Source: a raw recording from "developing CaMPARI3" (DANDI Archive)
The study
CaMPARI is a fluorescent calcium sensor that violet light converts permanently from green to red while calcium is high. Its fluorescence also dims reversibly on binding calcium, the opposite sign to GCaMP. To develop CaMPARI3, the authors expressed CaMPARI1 and candidate variants in mice with viral vectors and compared them by two-photon imaging of visual cortex.

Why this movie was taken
It is one of many recordings made to compare variants. It shows variant 11, delivered by retro-orbital injection of a PHP.N-capsid virus, in living mouse phpV11-1, about 60 µm deep by the recording's name, imaged at 950 nm during visual stimulation (type and timing not stored). Left: fluorescence. Right: the same area, with the fall below each pixel's 85th percentile, in noise units, shown as white. The clip runs 0 to 59.6 s in 150 frames of 12 averaged raw frames each (about 0.4 s). It is a 172x172 px crop of a 512x512 field, smoothed in time and space (more on the right); crop and excerpt were placed using the authors' traces, so are not a random sample. Motion and bleaching are uncorrected; noise mottle, tissue movement, stray light and vessel shadows can also show. Scale not recorded.

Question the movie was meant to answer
Does this variant's fluorescence change in living cortex during visual stimulation, and if so where and when?

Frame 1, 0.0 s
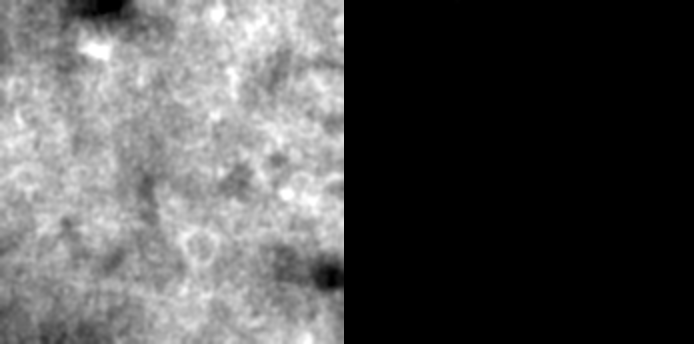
This is the upper visual cortex of a living mouse. If the nominal 60 µm depth is right, it is probably layer 1, where apical dendrites of deeper pyramidal cells meet incoming axons and scattered interneurons. The neurons carry CaMPARI variant 11, delivered through the blood by a PHP.N virus, a route that generally gives widespread expression. The dense, finely mottled fluorescence fits sensor-filled neuropil, in which single processes mostly cannot be resolved. A few cell bodies stand out as rings, the clearest in the lower middle of the tissue, as expected if the sensor fills cytoplasm but is sparse in the nucleus. The dark patches at the margins are probably blood vessels or their shadows, since blood carries no sensor.

When neurons fire or receive strong input, calcium enters through voltage-gated channels and synaptic receptors, binds the sensor's calmodulin and dims it; pumps and buffers then restore calcium and brightness. Visual drive should therefore appear as transient dimming, either in single cells or across neuropil.

At present the dimming map is blank, which means only that the tissue is at or above its bright reference level. That is consistent with low calcium but weak evidence of rest, because uncorrected bleaching would also make the earliest frames brightest. Nor does the frame tell us whether a stimulus is on.

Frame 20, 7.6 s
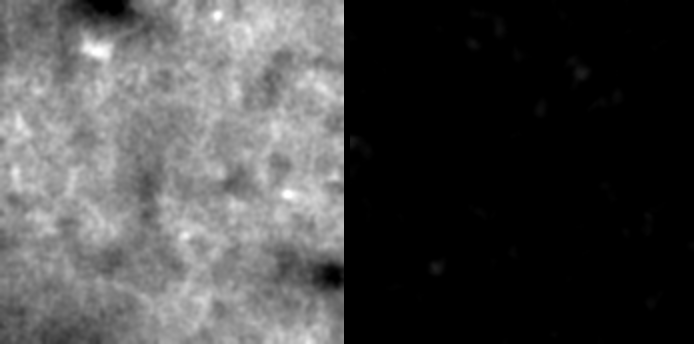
The whole tissue loses fluorescence steeply at first, by about 7% within 6 s apart from a brief partial recovery near 4.4 s, and then levels off. A decline that starts fast, slows and is shared across the neuropil fits bleaching or settling at the onset of scanning better than a spreading rise in calcium. The dimming map stays nearly blank meanwhile, because the tissue is still at or above its reference.

The clearest local event is in a short, bright process in the upper right, probably a dendrite or axon segment or the rim of an unresolved cell. It dims from about 5 s, is lowest at 6.0 s, some 5 to 6% below its usual brightness relative to nearby neuropil, and has largely recovered by 7.6 s. A small bright spot near the upper edge dims and recovers with it. Calcium entering both, perhaps as parts of one neuron, would do this. So would a local depth shift, because thin structures change brightness easily when displaced by a few micrometres (PMC7318612).

The ring-shaped neuron shows no calcium transient. Its outline becomes uneven around 7 s, but its rim stays about 10% brighter than the neuropil throughout. Nothing yet ties any change to a stimulus.

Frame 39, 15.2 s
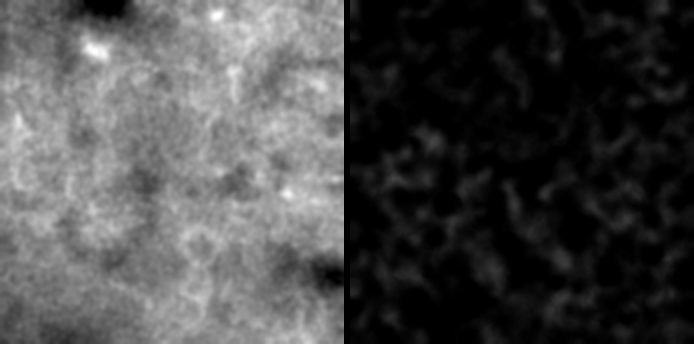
The ring-shaped neuron probably has a calcium transient. Relative to the neuropil around it, its soma starts to dim at about 10.8 s, is some 5% dimmer at 12.0 s and has mostly recovered by 13.6 s, and a soma-sized patch appears on the dimming map over the same seconds. A burst of spikes would do this, opening voltage-gated channels so that entering calcium quenches the sensor. The rim and the dark centre fall together. Quenching in the cytoplasm in and just above or below the plane would give that, whereas slipping out of focus should bring the centre up toward neuropil brightness. Neighbouring tissue does not shift sideways, although a local depth change is not strictly excluded.

The neuropil brightens by about 1% between 8.4 and 10.0 s, then falls by about 3% by 13.6 s and stays there. The fall begins with the neuron's event. A modest calcium rise in many dendrites and axons, as visual drive or arousal might cause, is possible, but it does not recover as the neuron does. Bleaching cannot explain the earlier rise but may add to the decline, and a focus drift could also contribute. Without stimulus times, neither change can be called a visual response.

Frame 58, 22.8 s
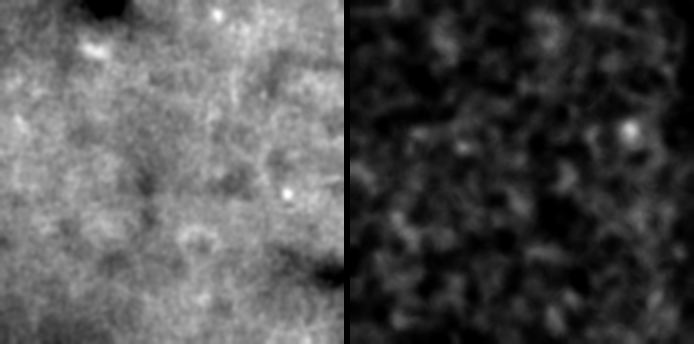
The ring-shaped neuron has a second calcium transient, the clearest activity so far. Its soma starts to dim at about 17.2 s, is lowest at 18.0 to 18.4 s, some 9% down relative to the surrounding neuropil, regains half by about 19.7 s and is back by about 21.6 s. The dimming patch fills the soma, is strongest at 18.4 s and fades through 20.4 s. A burst of spikes would do this, opening voltage-gated channels so that calcium quenches the sensor within a second. The slower return reflects calcium clearance and probably calcium leaving the sensor, which is slow in the original CaMPARI (PMC6202339).

Movement explains this poorly. The whole soma becomes dimmer than the neuropil, and its centre dims as much as its rim, while the fine processes just below and neighbouring bright spots hold their places. Cell bodies also change relatively little when displaced by a few micrometres (PMC7318612).

The neuropil falls by about 1.4% as the event begins and does not recover with it, which fits bleaching, focus drift or weak shared activity. A small site on the right dims from about 20.8 s as its bright spot fades, and is still strengthening on the map at 22.8 s. Two somatic events about 6 s apart hint at repeated drive, but stimulus times are missing.

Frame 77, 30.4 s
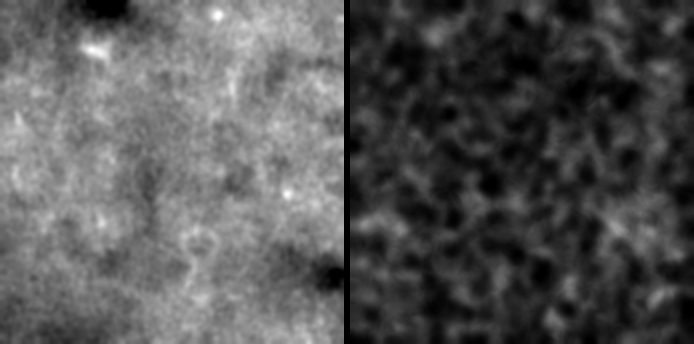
The small site on the right reaches its dimmest at about 23.2 s, roughly 6% below its usual brightness relative to nearby neuropil, then recovers quickly: its patch is weaker at 24.0 s and lost in the mottle by 25 to 26 s. A brief calcium rise, then cleared by pumps and buffers, would do this, probably in a process or the edge of a cell, since no ring is resolved there. A small structure like this could also fade by slipping briefly out of the plane.

The ring-shaped neuron has no third transient. Its outline is clearest around 25 to 26 s and slightly softer around 27 to 29 s, but its rim stays about 8 to 10% brighter than the neuropil and its centre does not dim. The 6 s spacing therefore does not repeat, weakening my hint of regular drive.

The neuropil eases toward its reference level around 25 to 26 s, then dims by about 1.5% by 29 s, most evenly on the lower right, and only slightly recovers. Bleaching alone would not give the earlier rise, but shared calcium and focus drift both could. No response can be tied to a stimulus.

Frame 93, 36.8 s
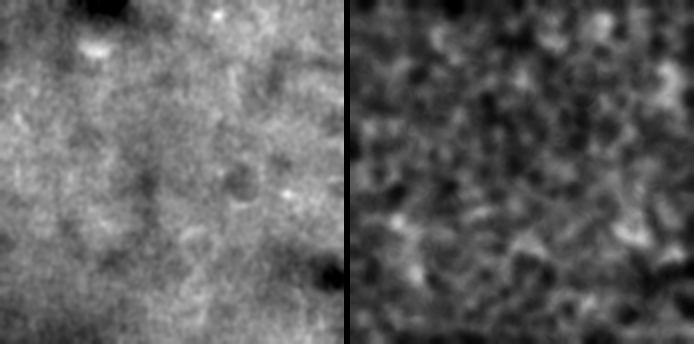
The neuropil passes through two weak shared dimmings, with no single neuron firing convincingly. It falls by about 1% at 34.4 s, regains much of that by 35.6 s, and falls again to a slightly lower level by 36.8 s. The partial recovery rules out a simple continuous drift. A short calcium rise in many dendrites and axons could do this, as could small changes of focus or of blood volume in the light path.

The dimming is patchy. A lower-left site strengthens from 33.6 s, peaks at 35.6 s and is weaker at 36.8 s, and patches appear on the lower right and at the right edge at 36.8 s. Brief calcium rises in small groups of processes are possible, but the lower-left dip is no deeper than chance dips elsewhere in the tissue.

The ring-shaped neuron softens around 34.4 to 34.8 s, when its rim falls from about 9% to 6% above the neuropil, and mostly recovers by 36.8 s. Its centre does not dim, so this is not the whole-soma change of its earlier events; noise or a slight focal shift would suffice. To its upper right, a dark, nucleus-like patch seen earlier gains a brighter lower rim, a weak hint of the same shift.

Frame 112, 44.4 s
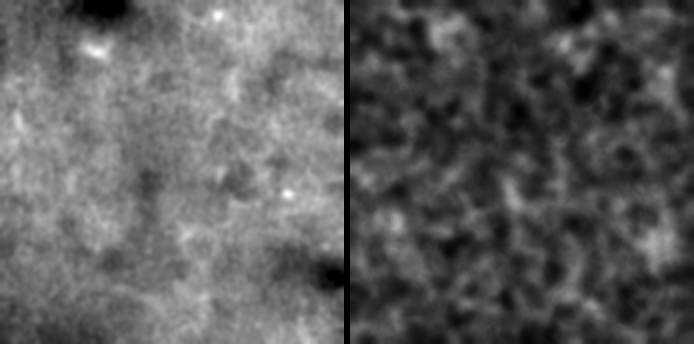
The neuropil passes through another brief, shared dimming, one of the clearest reversals so far. Most of the tissue recovers toward its reference level by 39.2 s, dims by about 2% to a minimum at 40.8 s, most strongly in the lower half, and regains about two thirds of that by 44.4 s. A short calcium rise shared by many dendrites and axons could do this. So could a small change of focus or of blood volume, and the tissue holds its place sideways throughout.

The ring-shaped neuron softens at 40.0 to 40.8 s, its soma dropping by about 2 to 3% relative to the neuropil with its centre included, and is back by 42.4 s. This is within the range that other patches of tissue show by chance, and no soma-sized patch stands out, so it cannot be counted as a third transient.

The lower-right site seen at 36.8 s peaks at about 37.2 s, nearly recovers by 38.4 s, dims again, is strongest at 41.6 to 42.4 s and matches its surroundings by 44.4 s. Outlasting the shared dimming by about a second favours local calcium, perhaps in a few processes. However, the change is small and lies beside the probable vessel, so vessel or tissue movement remains possible. Stimulus locking cannot be judged.

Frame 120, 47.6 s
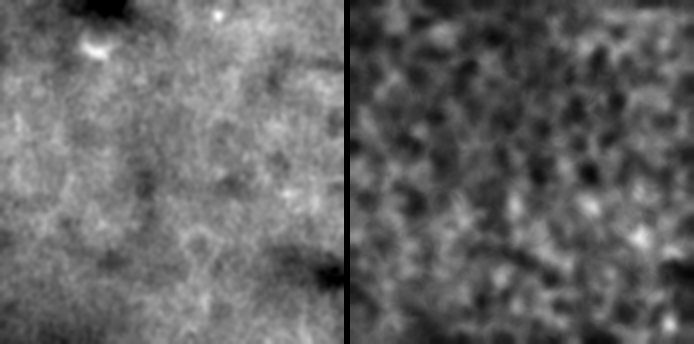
The neuropil dims by about 1% from 44.8 to 47.6 s, and no neuron fires detectably. A weak calcium rise spread over many processes could do this, as could slow bleaching or a slight drift in focus, and nothing here separates them.

The ring-shaped neuron is unchanged within the noise. Its outline is as strong at 44.0 to 44.8 s as at 46.0 to 46.4 s, and only marginally weaker by 47.6 s, with no soma-sized dimming. It therefore probably stays below the firing that would load its soma with calcium. The small bright process to its upper right does lose contrast between 44.8 and 47.2 s. Local calcium or a slip of this thin structure out of the plane could explain that, but without a matching change in the neuron it is weak evidence of a shift through the whole tissue.

Dimming also appears at the left edge of the dark, nucleus-like patch around 45.6 to 46.0 s, then just below it by 47.2 s. Calcium filling one soma should dim its cytoplasm more evenly, and neither patch exceeds chance dips elsewhere.

The lower-right site strengthens again from 45.6 s, peaks near 46.4 s and narrows to a compact spot by 47.2 s. Local calcium in processes and displacement both remain possible.

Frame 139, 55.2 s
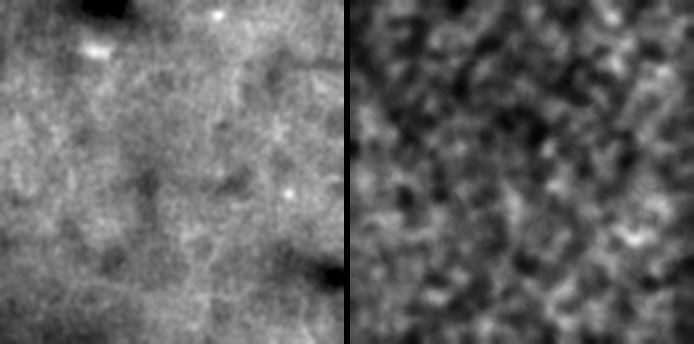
A small site on the right, the one that dimmed around 23 s, dims a second time: it falls by about 4% relative to nearby neuropil from 52.4 s, is lowest at 53.6 s and has recovered by 54.8 s. Its bright spot fades and returns with it. Brief calcium entry into a process fits, and recurrence at the same place strengthens that, but so small a structure could also leave the plane twice.

The lower-right site dims again too. Its spot broadens to roughly cell-body size by 48.8 s, is strongest at 49.2 to 49.6 s and has broken up by 51.2 s, with weaker dimming until it forms a crescent at 55.2 s. Seconds-long calcium rises would do this, but the drop is only about 3%, little beyond chance dips elsewhere, no soma is resolved there, and it adjoins the probable vessel.

Neuropil dimming is shared and reversible: the tissue is low around 50 s, recovers by 52.4 s, dips by about 1.6% at 53.6 s and partly recovers by 54.8 s. Shared input, blood volume and focus could each contribute, and the right-hand site dims within the last dip. The ring-shaped neuron stays clear through 52.8 s and softens around 54.8 s without soma-sized dimming, giving no transient. None of this can be tied to visual stimuli.

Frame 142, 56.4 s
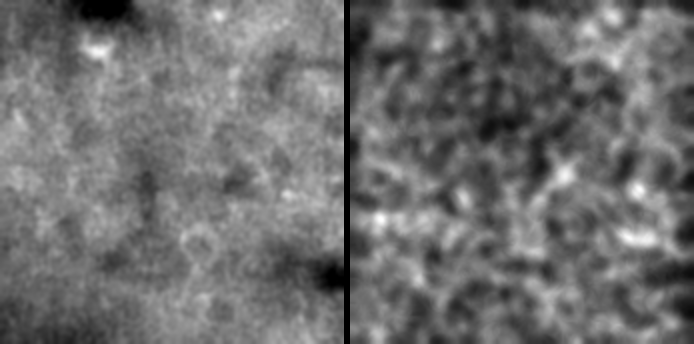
The neuropil dims together by about 1% within just over a second, the main change in this interval, with several small patches strengthening on the left from 55.6 s. A brief calcium rise in many dendrites and axons would do this, as might a small depth shift or a change in blood volume; the speed and spread do not separate them.

The ring-shaped neuron is not firing detectably. Its outline regains its usual contrast by about 56.0 s, and there is no soma-sized dimming. The small bright process to its upper right fades as a compact dimming patch appears exactly on it, and another patch grows at the upper left edge of the dark, nucleus-like patch. Calcium entering these processes could quench their sensor. A slight movement out of the plane could also dim such thin structures, but the neuron's change is too small to show that the whole plane has shifted.

The lower-right site stays dim and stretches sideways into a band. This is not the shape of one active soma, and it still lies beside the probable vessel, so calcium in several processes and tissue movement both remain possible. No stimulus link can be made.

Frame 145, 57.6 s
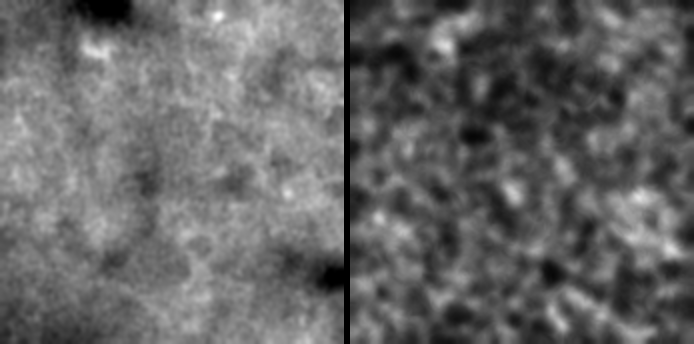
The neuropil recovers by about 1% within 1.2 s, reversing the shared dimming that preceded it, most visibly on the lower left. Calcium clearing from many dendrites and axons, a return of focus or falling blood volume could all restore brightness this way. Bleaching could not, so it is not the only process at work.

The ring-shaped neuron dips slightly in contrast around 57.2 s and has its usual outline again at 57.6 s, with no soma-sized dimming, so it shows neither firing nor a lasting loss of focus. The fine processes just below it are easier to see, and the small bright process to its upper right begins to recover its contrast. A small depth change would bring such neurites in and out of the plane, though these changes are close to the noise.

Dimming at the upper left edge of the dark, nucleus-like patch also weakens. The lower-right band loses its compact form and spreads upward and toward the tissue edge, further weakening the case for one active cell. A patch grows on the bright structure beside the upper probable vessel, which dims by about 3% relative to its surroundings; local calcium or vessel movement could explain it. No stimulus link can be made.

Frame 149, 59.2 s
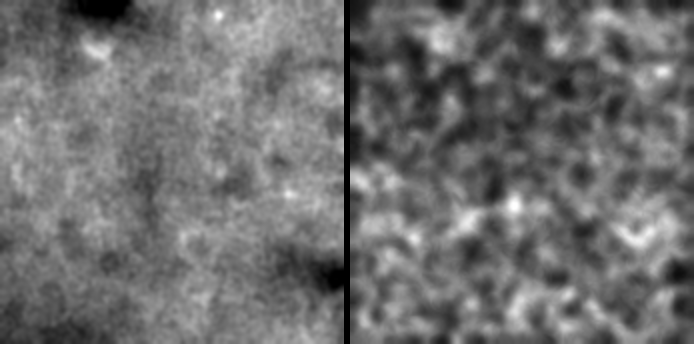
The neuropil dims again by about 1% from 58.4 s, most clearly across the lower half and left. This repeats the shared fall and recovery of the last few seconds. Weak activity common to many dendrites and axons could drive it, but so could slow changes in blood volume or focus.

The ring-shaped neuron does not fire detectably. Its outline is at its clearest for many seconds at 58.0 to 58.4 s and settles back to its usual contrast by 59.2 s, where the ring can still be followed against the neuropil. No soma-sized dimming marks it.

The best candidate for local calcium is a band in the middle-left neuropil. Two patches strengthen from 58.4 s, joined by a weaker bridge, as might happen if calcium entered a dendrite or axon. However, no process is resolved there, the dip is no deeper than many chance dips elsewhere, and the brighter patch lies beside a dark, probably vascular strip, so tissue movement remains plausible.

The lower-right site narrows to a crescent again, as at 55.2 s; recurrent calcium or a returning tissue edge could produce this. The patch beside the upper vessel weakens. None of these changes can be tied to a visual stimulus.

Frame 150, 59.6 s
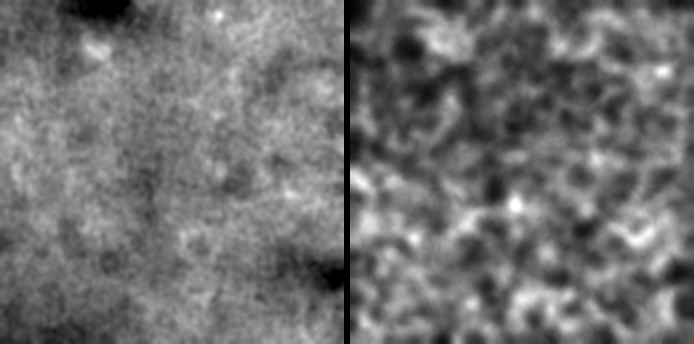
The tissue changes little in this last 0.4 s: the neuropil slips slightly further, to its lowest level of the clip, and no cell starts to fire. Continued shared dimming, slow bleaching or focus drift would each fit so small a change, and it tells us only that the tissue has not returned to its starting brightness.

The ring-shaped neuron keeps its outline, with its rim still about 9% brighter than the neuropil and no soma-sized dimming. Its calcium is therefore probably near rest, as it has been since its second transient ended at about 21 s.

The compact dim site beside the dark, probably vascular strip stays in place, as does the lower-right crescent. Lasting calcium in unresolved processes could hold them dim, but so could displaced tissue next to vessels. Weak dimming strengthens slightly at the left edge and in the lower neuropil, by little more than the mottle.

The clip therefore ends with two probable somatic transients in one neuron behind it, at about 11 to 14 s and 17 to 21 s. Without stimulus times it cannot show whether this variant reports visual responses here.

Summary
Neurons in the upper visual cortex carry CaMPARI variant 11 in their cytoplasm, leaving ring-shaped cell bodies within dense neuropil. When calcium enters during firing or synaptic input, it binds the sensor and dims it; clearance then restores brightness. Activity should therefore appear as transient dimming.

The ring-shaped neuron does this twice. Relative to nearby neuropil its soma dims by about 5% at 12.0 s and about 9% at 18.4 s, each time within roughly a second and recovering over two to three; afterwards it stays near rest. A process in the upper right dims at 6.0 s, and a small site on the right dims at 23.2 and again at 53.6 s. The neuropil falls steeply at first, about 7% in 6 s, then more slowly, to about 14% overall. Shared dips of 1 to 2% are superimposed, as at 40.8 and 53.6 s. The early fall fits bleaching or settling, but the reversals need another cause. The tissue barely moves sideways; depth shifts cannot be excluded.

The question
The movie answers this in part. Fluorescence does change where and when a neuron would make it change: one soma dims as a whole at about 11 to 14 s and 17 to 21 s, its centre as much as its rim, ending dimmer than the neuropil the second time. That is probably calcium, because loss of focus should only blend the soma into the neuropil. The upper-right process and the right-hand site are weaker candidates, since thin structures fade easily with small depth shifts. The lower-right site beside a probable vessel dims repeatedly after 36.8 s, but little beyond chance, and neuropil dips have no secure cause. Because stimulus times are missing, whether any change is a visual response is not answered. In other work, some visual cortical neurons expressing CaMPARI1 or CaMPARI2 dimmed during drifting gratings under the same 950 nm excitation (PMC9871923), so such a response is plausible here. The excerpt was also chosen for a clear dip, so it says nothing about how common responses are.

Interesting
First, the ring-shaped neuron's two events, 6.4 s apart, are not repeated in the next 40 s. If the nominal depth is right, it may be a layer 1 interneuron firing bursts. I am fairly confident of calcium, less so of the cell type. A calcium-insensitive reference fluorophore, an interneuron marker and stimulus times would test this.

Second, neuropil dims and recovers together over seconds. This could reflect shared input or arousal, vessel dilation with more blood absorbing light, or focus drift. I am sure of the reversals but not of the cause. Pupil and running records, a reference fluorophore and a calcium-insensitive variant would help separate these.

Third, the right-hand site dims twice, 30 s apart, as its bright spot fades and returns. This may be one dendrite or bouton cluster activated again, or a thin process leaving the plane. Imaging several depths at once would distinguish them.

